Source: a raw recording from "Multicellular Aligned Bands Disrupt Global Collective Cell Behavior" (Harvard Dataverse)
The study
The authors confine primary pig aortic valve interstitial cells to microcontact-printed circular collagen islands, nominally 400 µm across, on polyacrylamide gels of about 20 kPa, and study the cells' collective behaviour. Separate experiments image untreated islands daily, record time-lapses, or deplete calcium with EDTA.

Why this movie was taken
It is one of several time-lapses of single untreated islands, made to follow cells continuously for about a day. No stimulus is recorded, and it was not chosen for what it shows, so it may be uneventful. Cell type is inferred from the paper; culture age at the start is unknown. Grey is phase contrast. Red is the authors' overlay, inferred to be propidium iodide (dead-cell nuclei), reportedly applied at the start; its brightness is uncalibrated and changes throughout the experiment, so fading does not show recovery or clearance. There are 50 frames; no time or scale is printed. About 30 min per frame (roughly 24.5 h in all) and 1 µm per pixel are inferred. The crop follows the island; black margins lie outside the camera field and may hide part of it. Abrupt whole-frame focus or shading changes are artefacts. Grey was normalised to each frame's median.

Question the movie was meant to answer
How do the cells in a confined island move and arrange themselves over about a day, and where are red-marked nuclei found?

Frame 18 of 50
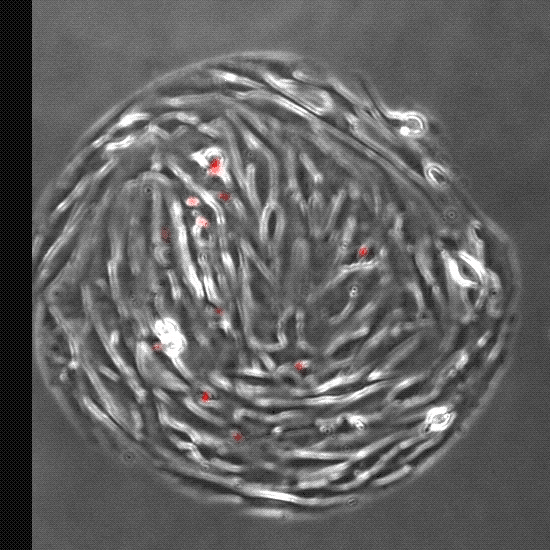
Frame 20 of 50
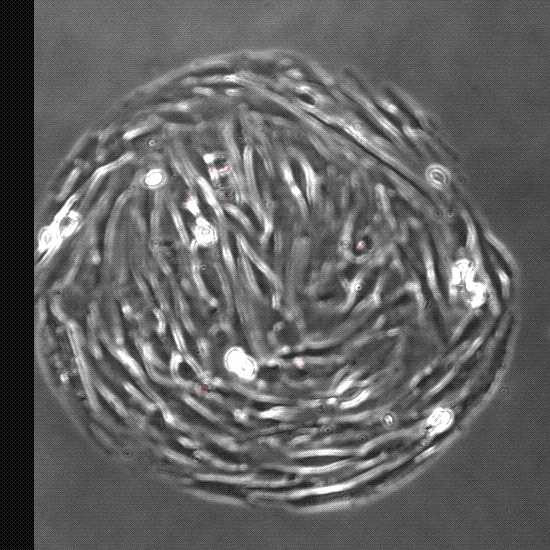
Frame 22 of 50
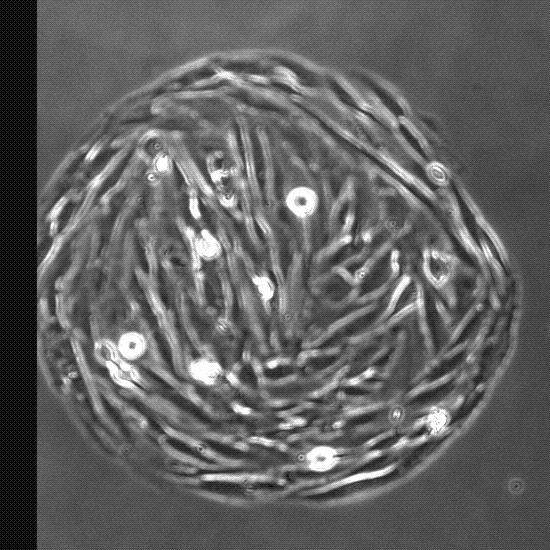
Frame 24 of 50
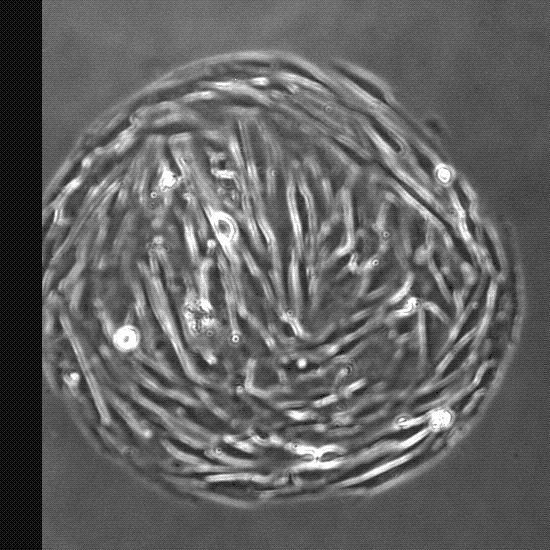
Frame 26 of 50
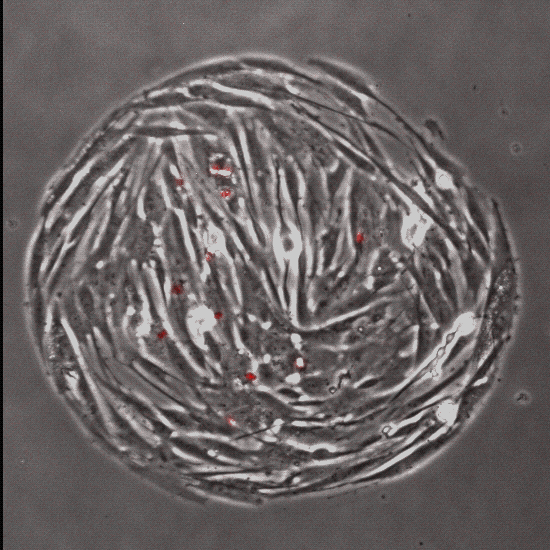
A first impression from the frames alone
One rounded cell appears to stay parked for hours, then surf the rim faster than the band. Seen: a small bright oval sits at the right rim, almost fixed, from about frame 18 to 30. A bright body then advances counterclockwise in nearly every frame and reaches the top rim by about frame 48, covering roughly 60 degrees of arc in about 9 h. The notes treated these as separate objects: the oval, the bright irregular cell and the rim sphere. If they are one cell, it stayed still while the band was reported to creep, then moved several times faster than the band average of about 40 degrees per day. It stayed rounded for about 16 h, too long for ordinary mitosis. Inference: a weakly attached live or dying cell switches from pinned to carried, perhaps passed along by neighbours. Identity across frames 30-31 and through the two-body stage near frame 40 is uncertain.

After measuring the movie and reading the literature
Rounded cell parks, then travels along the rim
In one cell island, a small rounded body stayed near one spot at the edge for about six hours and then travelled about 60 degrees around it in about nine, at a time when the cells beside it were also moving that way.

What could not be tested comes first. Whether the body is loosely attached, on top of the sheet, alive, or crawling needs labels and a z-stack. The source paper could not be opened.

What is seen is one body in one of four movies. A spindle-shaped cell at the right rim narrows into a small oval during frames 10-19. From frame 18 to 30 it barely moves, at -0.42 degrees per frame. From 30 to 48 it travels counterclockwise through 61 degrees at 3.35 degrees per frame, then stalls. A dead nucleus that stays put rules out stage drift. The park-then-move sequence is therefore real, if it is one body throughout.

It probably is. A bright body is visible in 32 of 33 frames; frame 32 shows only two dots, and a body of the same size is back in frame 33. The largest jump, however, falls at the onset of motion, and a second body touches it in frames 39-41. It is 20-24 px across, against 30-33 px for four large round cells, only one of which was checked to divide. It shows no clear red, but a visibly reddish body also failed to stand out in five of seven frames, so this says little about viability.

Does it outrun the band? Averaged over each phase, texture near the body moves at 0.00 degrees per frame while it is parked and 2.25 while it travels, so the body is about 1.5 times faster than its surroundings. The range by window is 1.3 to 3.4. Frame-by-frame estimates are less kind: they show the outer band moving at around one degree per frame or more while the body is parked, and streaks farther ahead also move then. The day-long average used by the first reader is a poor baseline, but a several-fold excess over part of the band is not excluded.

The sheet's outer edge advances along a bare strip of rim at about 7-8 degrees per frame around the same time. At 35-40 degrees it arrives after the body, so it is not shown to push it.

I favour a rounded passenger carried by its neighbours, at about even odds. Active crawling, an identity swap and release from pinning remain open.

None of three other movies repeats the sequence. One body followed in each also stays round for hours, and the one in 1-2 drifts clockwise along the rim.

The nearest paper opened, PMC4824460, covers collective rotation on circular patterns. What remains is one rounded body's stop and go, an ordinary event seen once.

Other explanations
1. Active migration of a live rounded or blebbing cell (about 0.2). For: changing outline in frames 29-38; faster than mean texture. Against: pooled texture changes speed in the same phases. Test needed, labels and z-stack: cannot be run.
2. Two objects joined at frame 32 or at the 30-31 jump (about 0.17). For: two dots only at frame 32; second body in frames 39-41. Against: same area and place in frames 31 and 33. Finer time sampling needed: not available.
3. Private release of a pinned cell with the band already moving (about 0.1). For: outer texture and farther-ahead streaks move while it is parked. Against: pooled nearby texture is near zero then.
4. Prolonged mitosis (under 0.02). Against: 20-24 px versus 30-33 px, rounded for many hours.
5. Stage drift or crop jump (under 0.01). Against: fixed red nucleus; the crop and focus jump is at frames 25-26, not 30.

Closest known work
Nearest paper opened: PMC4824460 (passages). Same: it reviews collective rotation on circular micropatterns and simulates cells on patterns. Differs: rotation is said to disappear above about 200 um; no rounded passenger in the passages read. Left as new: only the single rounded body's stop and go in a rim band.
PMC10778193: opened in passages; same group and cell type, spheroids; no rim transport in the passages read.
PMC4799373: abstract only; fibroblasts migrate tangentially along a wound edge and assemble tissue there.
PMC8854302: abstract only; modelled edge currents of active nematic particles in circular confinement.
PMC10334361: not openable; same islands and bands by record; whether it tracks rounded cells is unknown.

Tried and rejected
Single-pair window correlations were noisy and partly disagree with the phase-averaged curves; both are reported. Averaging can favour zero shift where fixed debris is present; distant-frame pairs gave lower peaks (0.03-0.28 versus 0.39-0.58). The first rim-front fit was inconsistent; the restricted fit was chosen after seeing it, so its slope is exploratory. Registration failed on a library argument; a fixed red nucleus was used instead. Two of six large-round size probes missed their cell. Hand seeds guided all tracks, and the 17-2 track jumps bodies at frames 24-25, so only 26-31 is used. Seven searches found no rounded passenger in a rim band. Processing: the crop follows the island, bright bodies are clipped, the focus jump at 25-26 lies inside the parked phase, and 30 min sampling can alias band texture; none makes a 204 px displacement against a fixed nucleus, but they can bias the band speeds.

